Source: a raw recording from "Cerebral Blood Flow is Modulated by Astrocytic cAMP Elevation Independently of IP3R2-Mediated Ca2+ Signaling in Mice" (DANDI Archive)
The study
The authors ask whether a rise in astrocyte cAMP changes the diameter of brain blood vessels in mice, and whether this needs calcium release through IP3R2. In test mice, cortical astrocytes express bPAC, a bacterial enzyme that makes cAMP under blue light.

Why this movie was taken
It is one of many recordings, from the control group for the bPAC mice, and was not chosen for what it shows. Male, 12 weeks, ketamine-xylazine anaesthesia; the file lists an Itpr2 (IP3R2) mutant strain, but the caption says only control, so the genotype is uncertain. Somatosensory cortex is seen from above by one-photon macroscope; albumin-mScarlet labels plasma, so surface vessels are bright. Left: fluorescence. Right: smoothed change from the first 18 s, -5% (black) to +5% (white), mid-grey none. Bright lines along both walls mean widening, dark lines narrowing, one of each movement. Blue light: 18.9 to 19.9 s; its camera leak can dim all vessels. The clip runs 0 to 119.2 s, 150 frames about 0.8 s apart, each averaging 4 raw frames. It is an excerpt, downsized, with sideways shifts and broad brightness changes corrected. Background bleaching can slowly brighten vessels evenly. Scale not recorded; orientation may be rotated or mirrored.

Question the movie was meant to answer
In a control mouse, does vessel diameter change after a 1 s blue-light pulse, and if so when and where?

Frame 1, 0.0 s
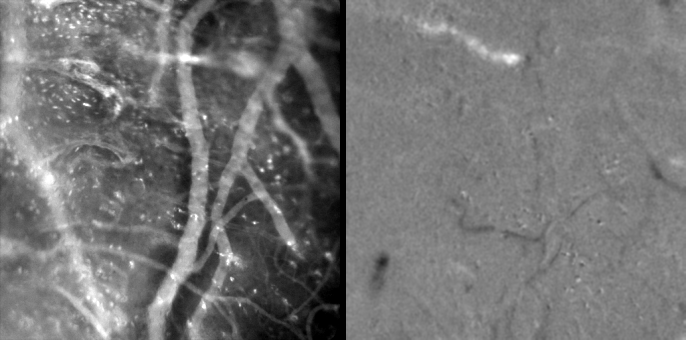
The surface vessels of mouse somatosensory cortex carry blood across the brain: pial arterioles feed vessels that dive into the tissue, and venules drain it. Albumin-mScarlet fills the plasma, so each lumen is outlined, while red cells exclude the label. Two long trunks with side branches cross the field, but one still frame cannot securely separate arterioles from venules. The scattered bright spots are possibly macrophages that have taken up albumin.

In arterioles, smooth muscle sets the diameter, and astrocyte endfeet sheathe vessels within the tissue. In test mice, blue light makes bPAC raise astrocyte cAMP; this control shows what the vessels do without that drive, whether spontaneously or from light itself.

The light is still 19 s away, and the system is near its resting state: the large trunks show almost no change along their walls. It is not perfectly still, though. A thin branch joining the central vessels is darker than its own 18 s average, and a winding streak in another small vessel is brighter. Each is a single line rather than a pair of wall lines, so passing changes in red-cell content or flow are as likely as a change of diameter.

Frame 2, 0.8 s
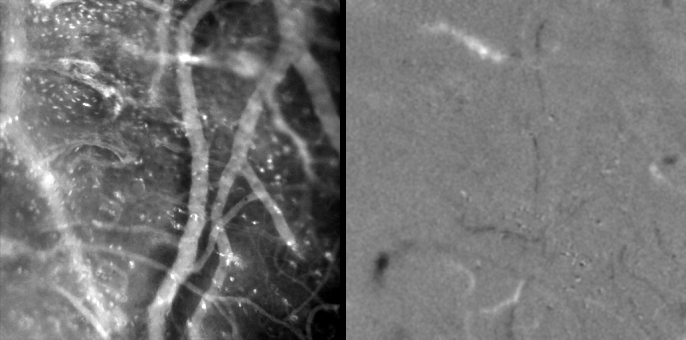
The small vessels are changing their contents faster than smooth muscle normally changes a diameter. Within 0.8 s, a thin side branch flips from darker to brighter than its average, the winding bright streak fades and shortens, and a new short bright streak appears beside the lower central trunk. Such quick reversals along single lines strengthen the earlier reading that uneven packets of plasma and red cells are passing through, because red cells displace labelled albumin. A passing shift in focus could add to this.

The central trunk shows a thin, broken dark line, slightly stronger than before. It is not matched along the opposite wall, so it does not establish narrowing; a slight sideways pulsation, or a stream of red-cell-rich blood inside the vessel, would look similar. The other large trunks stay near baseline. With the light pulse still 18 s away, this is the spontaneous flicker against which any later response must be judged.

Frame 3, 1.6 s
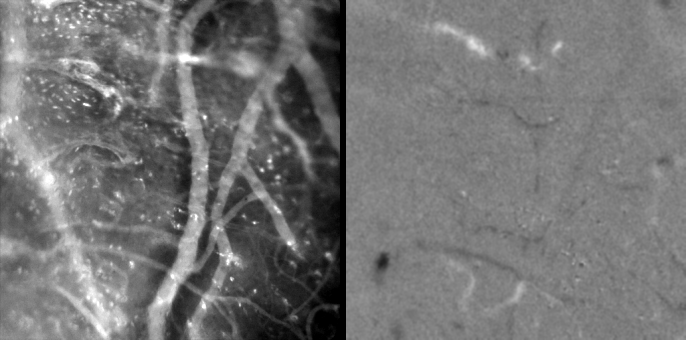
Small vessels are still exchanging plasma-rich and red-cell-rich blood, while the large trunks hold their calibre. In the winding vessel the blood probably moves away from the central trunk. The end of the bright streak nearest the trunk has retreated step by step since 0 s, as if red-cell-rich blood were following the plasma column. Two new short bright segments have now appeared beyond that end, where the vessel would meet and cross the trunk, with a darker gap between. They could be the next plasma-rich column arriving in a fine vessel that lies over the trunk.

Two other thin paths have dimmed: a fine curved one crossing the central trunk, and a longer one following the side branch across the trunk's lower end. Each dims as a single line rather than a pair of walls, so more red cells displacing albumin is likelier than constriction, though vessels this narrow could hide a small diameter change.

The dark line along the central trunk has largely faded, which argues against sustained narrowing. All of this is spontaneous, 17 s before the light.

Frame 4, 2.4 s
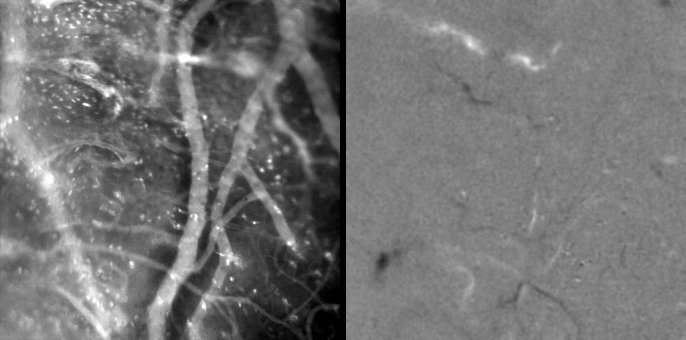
Small vessels keep swapping plasma-rich for red-cell-rich blood, now most clearly around the branch at the lower end of the central trunk. The upstream or downstream order cannot be read, but the long side branch that had dimmed is now slightly brighter than average, while the short streak beside the trunk and the path continuing beyond it have both gone from bright to dark. Connected segments reversing within 0.8 s fit passing changes in red-cell content better than smooth-muscle contraction and relaxation.

Another fine path below the winding streak has newly dimmed, while that streak's two far pieces have lengthened and nearly joined, supporting a single plasma-rich column.

Along one edge of the central trunk, faint darkness has given way to a short bright line. The opposite wall shows no match, so this is probably slight sideways movement or uneven contents, not dilation. The large trunks otherwise hold their calibre before the light.

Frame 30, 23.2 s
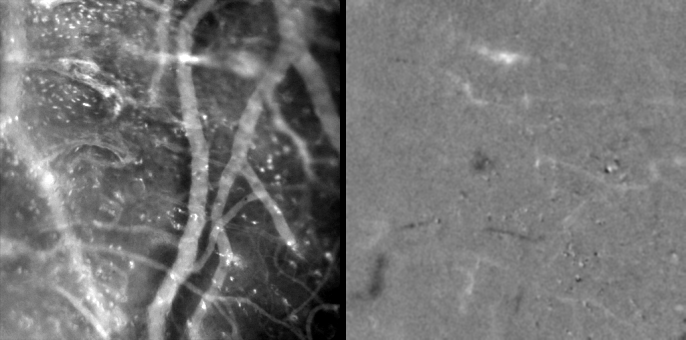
Three seconds after the blue light, the large pial trunks hold their calibre: neither wall pair shows matched lines, and the central trunk's mean width stays within about 0.5% of its resting value. Its whole lumen dimmed once, at 19.2 s, which is the light leak rather than constriction. In mice without light-sensitive proteins, strong blue light can dilate surface arterioles but not veins (PMC5290324). No such early response is detected here, though a slower one remains possible.

The trunk was not perfectly still before the light. Near 5 s it widened by about 1% for some 2 s, mostly at one wall, while the curved side branch brightened.

Small vessels keep exchanging plasma-rich and red-cell-rich blood. The fine path below the winding streak, dimmed at 2.4 s, is now brighter than average. The side branch across the trunk's lower end alternates with the short branch meeting it: whenever one fills with red cells, the other tends to clear. The dark patch beside the left trunk turned bright at about 9 to 15 s before darkening again, so it is probably a small vessel changing its contents. A diffuse patch between the left and central trunks has darkened since about 12 s, so the light did not start it.

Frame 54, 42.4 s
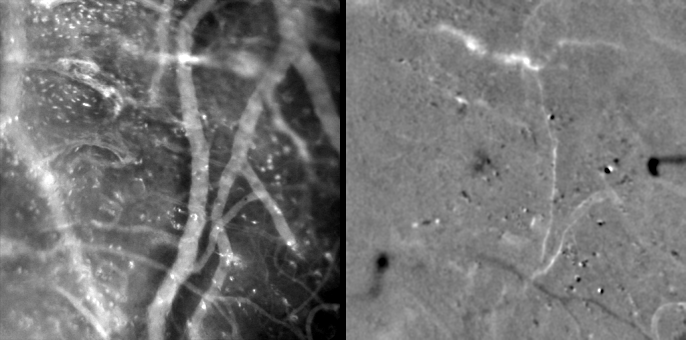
Twenty-two seconds after the light, the large trunks show no sustained dilation or constriction, but the central trunk has just widened slightly. Its mean width is about 1.7% above rest, several times its resting scatter, almost all by one wall moving outward within about 1 s. The opposite wall has not moved inward with it, so sideways movement alone does not explain this. The curved side branch brightened in the same frame, at both edges in part. A similar, smaller event occurred near 5 s, before the light, so this is probably a spontaneous pressure or volume fluctuation, although plasma-rich blood along the wall could contribute.

Separately, since about 28 s both of that trunk's walls have crept the same way, which is a shift rather than a calibre change.

The hooked segment beyond the right-hand trunk lost label at about 32 s and has stayed dark for 10 s, while its adjoining arm is brighter than average. It probably holds stalled, packed red cells, or has narrowed, with plasma still reaching the arm. Brief losses before the light argue against the light as the cause. The upper winding vessel, mostly red-cell-rich from about 25 s, has carried plasma-rich columns away from the trunk since about 37 s.

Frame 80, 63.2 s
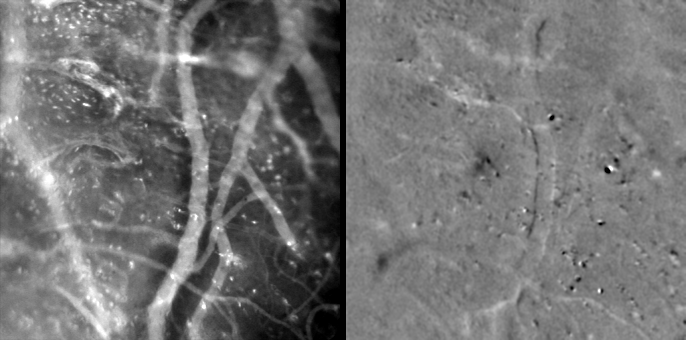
Forty-three seconds after the light, the large trunks show no sustained widening or narrowing. The central trunk's small widening peaked near 43 s at just under 2% and had subsided by 46 s. One of its walls now carries a thin dark line, strengthening over about 2 s, while the other is faintly bright. Both walls have moved the same way, so this is a small sideways shift, not constriction.

The hooked segment regained label at about 57 s, after roughly 25 s of darkness. Near 48 and 54 s plasma entered only its bend while the far limb stayed dark, as expected if packed cells blocked that limb. Flickering has followed, so the stall was temporary.

The small branch beside the lower central trunk filled with plasma-rich blood at about 51 to 55 s. The bright column cleared first at its far end and last at the trunk, so its blood was probably moving toward the trunk. Red-cell content still reverses rapidly elsewhere: the side branch across the trunk's lower end and the branch meeting it continue to alternate in opposite senses, so their junction possibly divides red cells unevenly. The patch between the trunks persists, unexplained.

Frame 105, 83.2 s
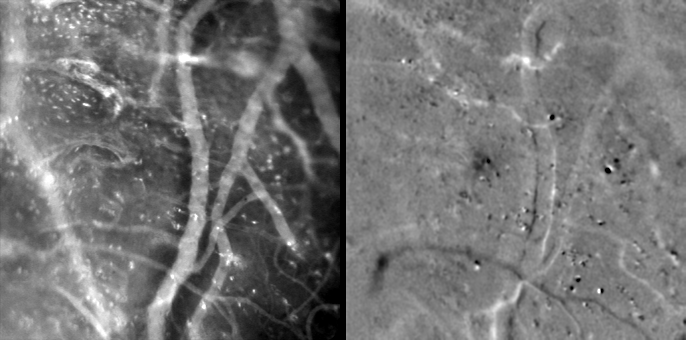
Sixty-three seconds after the light, the pial trunks still show no convincing dilation or constriction. The central trunk's bright wall line has persisted, with a dark line on the opposite wall that strengthened at the end. Both walls have moved the same way by about 1 to 2% of the trunk's width, while the width itself has stayed within about 0.5% of rest. That is displacement, not a change of calibre.

Red-cell traffic remains the main activity, but its balance has changed. The branch meeting the long side branch used to fill with red cells every few seconds. Since about 67 s it has stayed plasma-rich, with one brief lapse at 81.6 s. The long side branch still alternates: it darkened along nearly its whole length within 0.8 s, then began recovering, too fast and uniform for ordinary smooth-muscle constriction. The other branch brightened as it darkened, again supporting uneven division at their junction.

The hooked segment lost label again from about 79 to 82 s and recovered by 83.2 s, so it probably stalls or packs intermittently. The fine winding path below the upper winding vessel grew brighter, peaking near 79 s, possibly because fewer red cells entered it.

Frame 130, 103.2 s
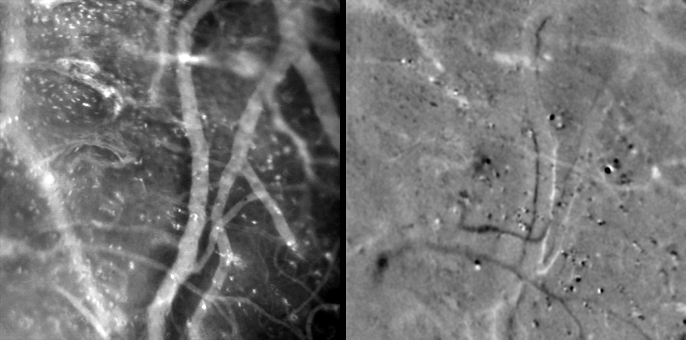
The pial trunks still show no matched widening or narrowing 83 s after the light. The central trunk keeps its dark line on one side and bright line on the other, and the neighbouring right-hand trunk now shows a fainter pair in the same order. A shared polarity favours a small local tissue shift over a calibre change or over plasma and red cells sorting separately in each vessel.

The hooked segment had its second long interruption, losing label for about 7 s from 87 s, and a shorter one from about 99 s; it was recovering by 101 s and bright by 102.4 s. Its stalls or packing therefore recur.

A small branch beside the lower central trunk gives a clear view of passing blood. It darkens first on its far side at 101.6 s, and within 1.6 s the darkness extends across the trunk, probably as a red-cell-rich column advances. A finer vessel crossing higher up gains label meanwhile. The long side branch and its brighter partner faded toward baseline together, again fitting uneven red-cell division.

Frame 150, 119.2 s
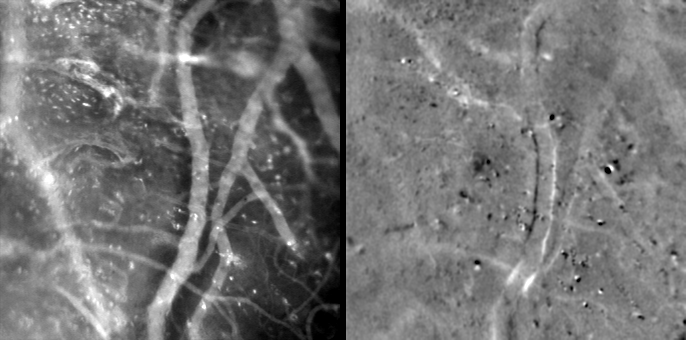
The central trunk has widened locally where the long side branch meets its lower end. Short bright streaks now lie along both walls there, and both walls have moved outward: the width is nearly 5% above rest at 117.6 s and about 8% at 119.2 s, when the clip ends. Nothing there exceeded about 2.5% before. The side branches have changed content many times without such a widening, so real local distension is likelier than passing contents, although plasma-rich blood hugging both walls could imitate it. Its cause is unseen; local smooth-muscle relaxation, or easing pressure from the branch at this point, are guesses. It comes 98 s after the light and is confined to a stretch about 1.5 trunk widths long, which makes a response to the pulse unlikely.

Elsewhere the trunk keeps its calibre, and its longer dark-bright pair still reflects a shift. Small vessels exchange blood rapidly: the long side branch is dark at 117.6 s, near baseline at 118.4 s and faintly bright at 119.2 s. The small branch that darkened across the lower trunk has regained label. The fine winding path below the upper winding vessel is bright up to the trunk again, probably as fewer red cells fill it.

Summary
Pial vessels distribute and drain cortical blood. Smooth muscle sets arteriolar calibre, while red cells displace albumin-mScarlet from the lumen, so label can change without any wall movement. Throughout the movie small vessels exchanged plasma-rich and red-cell-rich blood, often within 0.8 s, before and after the light alike.

The central trunk held its mean calibre to within about 1% for most of the time. It widened briefly by about 1% near 5 s, before the light, and by just under 2% near 43 s, mostly at one wall each time. From about 28 s its two walls crept slowly the same way, giving the persistent dark-bright pair, which is a shift. In the last 2 s its lower end, where the long side branch meets it, widened at both walls by up to about 8%, and the clip ended before this resolved.

The hooked vessel beyond the right-hand trunk lost label from about 32 to 57 s, with plasma entering only its bend near 48 and 54 s, and again at about 87 to 94 s. Shorter losses occurred before the light and between these episodes, so intermittent red-cell packing or stalling is likely, although narrowing is not excluded.

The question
The vessels showed no diameter change that can be tied to the light. The central trunk's mean width was unchanged at 20 to 24 s. Its brief widening near 43 s resembled one near 5 s, before the pulse. Its local widening from 117.6 s is probably real, but comes 98 s after the pulse, at one short stretch, and its outcome is not seen. Spontaneous diameter changes therefore do occur here, and a later response must be judged against them. This null has value because strong blue light can dilate surface arterioles, but not veins, in mice without light-sensitive proteins (PMC5290324). The answer remains partial: arterioles were not securely identified, changes below about 1% would be missed, small vessels cannot be measured, and a single control cannot separate slow light effects from spontaneous change.

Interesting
1. The central trunk's lower end widened locally by about 8% within about 2 s at the end. Confidence that both edges moved is high; that the wall itself relaxed is moderate, since plasma hugging both walls could imitate it. The rest of the recording, with smooth-muscle calcium imaged alongside wall position, would test this.

2. The hooked vessel repeatedly loses label, once for about 25 s. It probably packs with red cells or stalls, perhaps behind a white cell. Brief spontaneous stalls occur in capillaries of healthy mice and lower their oxygen (PMC12340613). Confidence in intermittency is high, in cause low. The long episode starts about 12 s after the light, but shorter ones precede it. Fast line scans with leukocyte labelling, with and without light, would test this.

3. The long side branch and the short branch meeting it changed in opposite directions throughout, alternating about every 2.5 s until about 67 s, after which the short branch stayed mostly plasma-rich. Their junction may divide red cells unevenly, and the balance then shifted. Confidence in the opposition is high, in the mechanism moderate; a faster rhythm such as breathing, sampled too slowly, could set the apparent period. Labelled red cells tracked at high speed would show the partition.

4. The upper winding vessel was mostly red-cell-rich from about 5 to 37 s, apart from brief plasma-rich spells, and mostly plasma-rich from about 37 to 95 s, its columns moving away from the central trunk over about 2 s. Red-cell supply to it may vary slowly. Confidence in direction is moderate, in cause low. Simultaneous flux measurements upstream would distinguish supply from focus.

